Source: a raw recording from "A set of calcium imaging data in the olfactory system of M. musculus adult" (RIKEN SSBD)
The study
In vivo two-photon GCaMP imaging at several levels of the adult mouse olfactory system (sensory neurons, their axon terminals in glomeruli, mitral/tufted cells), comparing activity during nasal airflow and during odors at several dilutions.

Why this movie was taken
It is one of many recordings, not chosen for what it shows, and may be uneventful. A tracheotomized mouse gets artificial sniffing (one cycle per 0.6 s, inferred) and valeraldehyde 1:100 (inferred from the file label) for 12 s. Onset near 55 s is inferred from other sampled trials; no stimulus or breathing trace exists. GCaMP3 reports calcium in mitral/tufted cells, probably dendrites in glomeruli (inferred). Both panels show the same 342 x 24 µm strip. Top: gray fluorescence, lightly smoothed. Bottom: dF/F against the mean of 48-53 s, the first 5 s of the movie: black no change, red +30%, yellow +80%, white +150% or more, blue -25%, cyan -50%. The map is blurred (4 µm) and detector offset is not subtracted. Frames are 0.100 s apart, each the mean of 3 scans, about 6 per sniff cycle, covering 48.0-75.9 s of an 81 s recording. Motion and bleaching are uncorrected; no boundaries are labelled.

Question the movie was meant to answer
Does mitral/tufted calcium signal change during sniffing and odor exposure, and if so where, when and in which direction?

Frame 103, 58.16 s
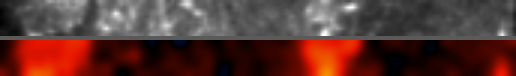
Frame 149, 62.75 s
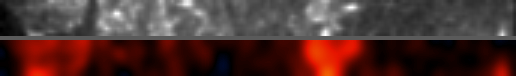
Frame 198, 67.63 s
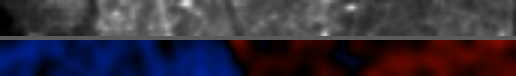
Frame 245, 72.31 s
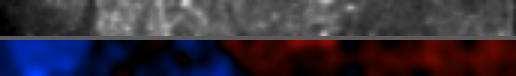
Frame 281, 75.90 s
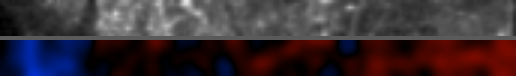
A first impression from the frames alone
One odor-excited glomerulus goes below baseline after odor while still following the sniff, then slowly recovers. Seen: after the inferred odor end (about 67 s) GCaMP3 sinks to about 14% below its 48-53 s mean across the whole patch, bounded at the gap. Sniff pulses continue at about 60% of their pre-odor size, and the mean climbs back to about 10% low by 74-76 s. The equally or more strongly excited dark-profile dendrites return only to near baseline, so response strength alone does not set the undershoot. The notes report a 12-15% undershoot in three repeats. Inference: glomerulus-specific receptor adaptation, lasting periglomerular inhibition or after-hyperpolarization lowers both the baseline and the airflow response. Focus change is not fully excluded in this trial, because other neuropil drifts upward at the same time.

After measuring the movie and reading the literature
Smell center dims after odor, breathing rhythm weakened
After 12 seconds of a strong smell, one cluster of output-neuron branches in the mouse smell center drops below its starting level and pulses about 40% less with each artificial breath, in four of four recordings of the same spot, while the cause remains untested.

The tests that would settle the cause could not be run: no blank trials, sensory terminals, airflow trace or reference channel. What follows is a solid observation in one compartment with an untested mechanism.

Mouse sensory neurons respond to air movement as well as odor, so a glomerulus under artificial sniffing has a drive before any odor arrives (established).

SEEN, 4 of 4 trials. The left compartment pulses with each sniff, rises by about 24% during valeraldehyde, then falls within about half a second of the inferred odor end to 13-15% below its starting level. In the main movie no pre-odor cycle is as low as any post-odor cycle. Its sniff pulses shrink to 0.59-0.65 of their peak-to-trough size. The step is bounded at the dark gap. Recovery is partial in three trials and absent in one. The first reader's numbers are confirmed.

Two neighbors help. A patch further right is more excited by odor but weakly sniff-coupled; it ends between about +3 and -8%. The bright compartment is nearly as sniff-coupled but weakly excited; it ends within about 6%, though its pulses also weaken, to 0.74-0.94. A model combining both drives fits the columns better, but it is post hoc and its coefficients are unstable.

Timing adds something. The left compartment's pulse is nearly in phase with its neighbor before odor, leads by 22-30 degrees during odor, and returns after.

INFERRED. Odor adapts the sensory neurons, whose weaker airflow response lowers both mean and pulse; 'baseline' was never silence. I give this 50%. Ogg and colleagues, the nearest paper opened, found that habituation after 30 s of odor spares responses to nerve stimulation, pointing to the periphery. Lasting inhibition is the main rival.

AGAINST. The more excited patch loses sniff gain inconsistently (1.02, 0.86, 0.67, 0.79). The right-hand neuropil's small sniff signal grows after odor in all four trials, unexplained. Neuropil brightens 4-8% in the main trial. Fine structure of the left compartment changes, in two trials more after odor than during it. Focus change or blood volume therefore keeps about 12%.

PROCESSING. Frame averaging and blur cannot create the drop; unsubtracted offset sets its size, and the 48-53 s window sets its zero.

The source, probably Iwata and colleagues 2017, could not be opened; odor phase shift is likely theirs. What remains as new is narrow: one compartment whose airflow-paced signal is weaker after odor, which sensory adaptation makes unsurprising.

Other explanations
With 50% for the main account, these sum to 100%.

1. Circuit inhibition (lasting periglomerular GABA, presynaptic GABA-B, cortical feedback), about 22%. FOR: can be glomerulus-specific and lower both mean and pulses. AGAINST: PMC8059884 finds suppressed M/T calcium usually accompanied by reduced glutamate input, though that includes inhibited ongoing release. Untested.

2. After-hyperpolarization of mitral/tufted cells, about 8%. FOR: follows strong firing. AGAINST: D is more excited in 4 of 4 trials and undershoots less; over 8 s seems long (inference). Untested.

3. Axial motion, or odor-locked blood volume dimming, about 12%. FOR: C and E brighten in the main trial; fine structure of A changes more after odor than during it in trials 24 and 25; B shifts laterally in trial 25; no reference channel. Losing about 40% of A's signal over a fixed background would mimic both effects. AGAINST: similar size in 4 of 4 trials with differing drift, within about 0.5 s of the inferred odor end, sharp at the gap, little in D.

4. Residual odor acting as an inhibitor, or weaker airflow once the odor valve closes, about 6%. FOR weaker airflow: B's pulses fall in 4 of 4 trials, to 0.74 in trial 21 where A is 0.62. AGAINST: in the other three B is 0.86-0.94 and A 0.59-0.65. A small global fall probably contributes.

5. Baseline chosen on a transient peak, about 2%. AGAINST: no pre-odor cycle reaches the post-odor mean in any of 4 trials. Activity before 48 s was not available.

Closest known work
PMC4585128 (Ogg 2015; opened): nearest. Same: reduced glomerular responses after prolonged odor in GCaMP mice, attributed to sensory neuron adaptation. Differs: 30 s odor, wide-field, tests odor pulses; the passages read do not treat the airflow response or an undershoot. What is left as new: in one compartment, 4 of 4 trials, the airflow-paced signal itself is weaker and the mean lower after odor.

PMC8059884 (2021; opened): suppressed M/T calcium usually accompanies reduced glutamate drive; names OSN adaptation as a candidate; 3.5% of glutamate responses are biphasic. Differs: suppression scored only to 500 ms after odor, not linked to airflow drive.

PMC13116878 (2026; opened at passages): glomerulus-specific basal activity partly driven by airflow. Differs: awake, minutes-long odor.

PMC3610170 (opened at passages): M/T glomerular response modelled as sniff-triggered transients that habituate. Differs: sniff drive after odor not described in those passages.

PMC7378796 (opened at passages): sniff-locking of OSN input and M/T cells. No post-odor test in those passages.

PMC6597857 (opened at passages): artificial inhalation at 0.25 Hz, M/T suppression relatively rare.

PMC6397952 (opened at passages): M/T responses to concentration decrements, adaptation proposed.

PMC3578271 (opened at passages): OFF and inhibited juxtaglomerular cells.

PMC4463813: mitral AHP; not opened.

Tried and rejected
Gray-panel traces alone: undershoot nearly twice as large because of display black level and gamma; kept only as a second measure.

Same ROI coordinates for all movies: two trials are displaced by 14 and 19 px, so ROIs were realigned.

'Response strength sets undershoot': rejected, D is stronger in 4 of 4 trials and undershoots less.

Purely multiplicative dimming: does not fit, since the mean falls 10-15% (24-28% in the gray panel) while pulses fall 35-41%; dimming over a fixed background is not excluded.

General loss of airflow as the whole cause: B pulses fall less than A in 4 of 4 trials, though only modestly less in trial 21.

Column model of undershoot = airflow x odor: suggestive only; coefficients are unstable between trials.

'Slow recovery' as a constant feature: absent in trial 25 (slope -0.03 %/s).

First registration attempt failed on a library argument; repeated in a check.

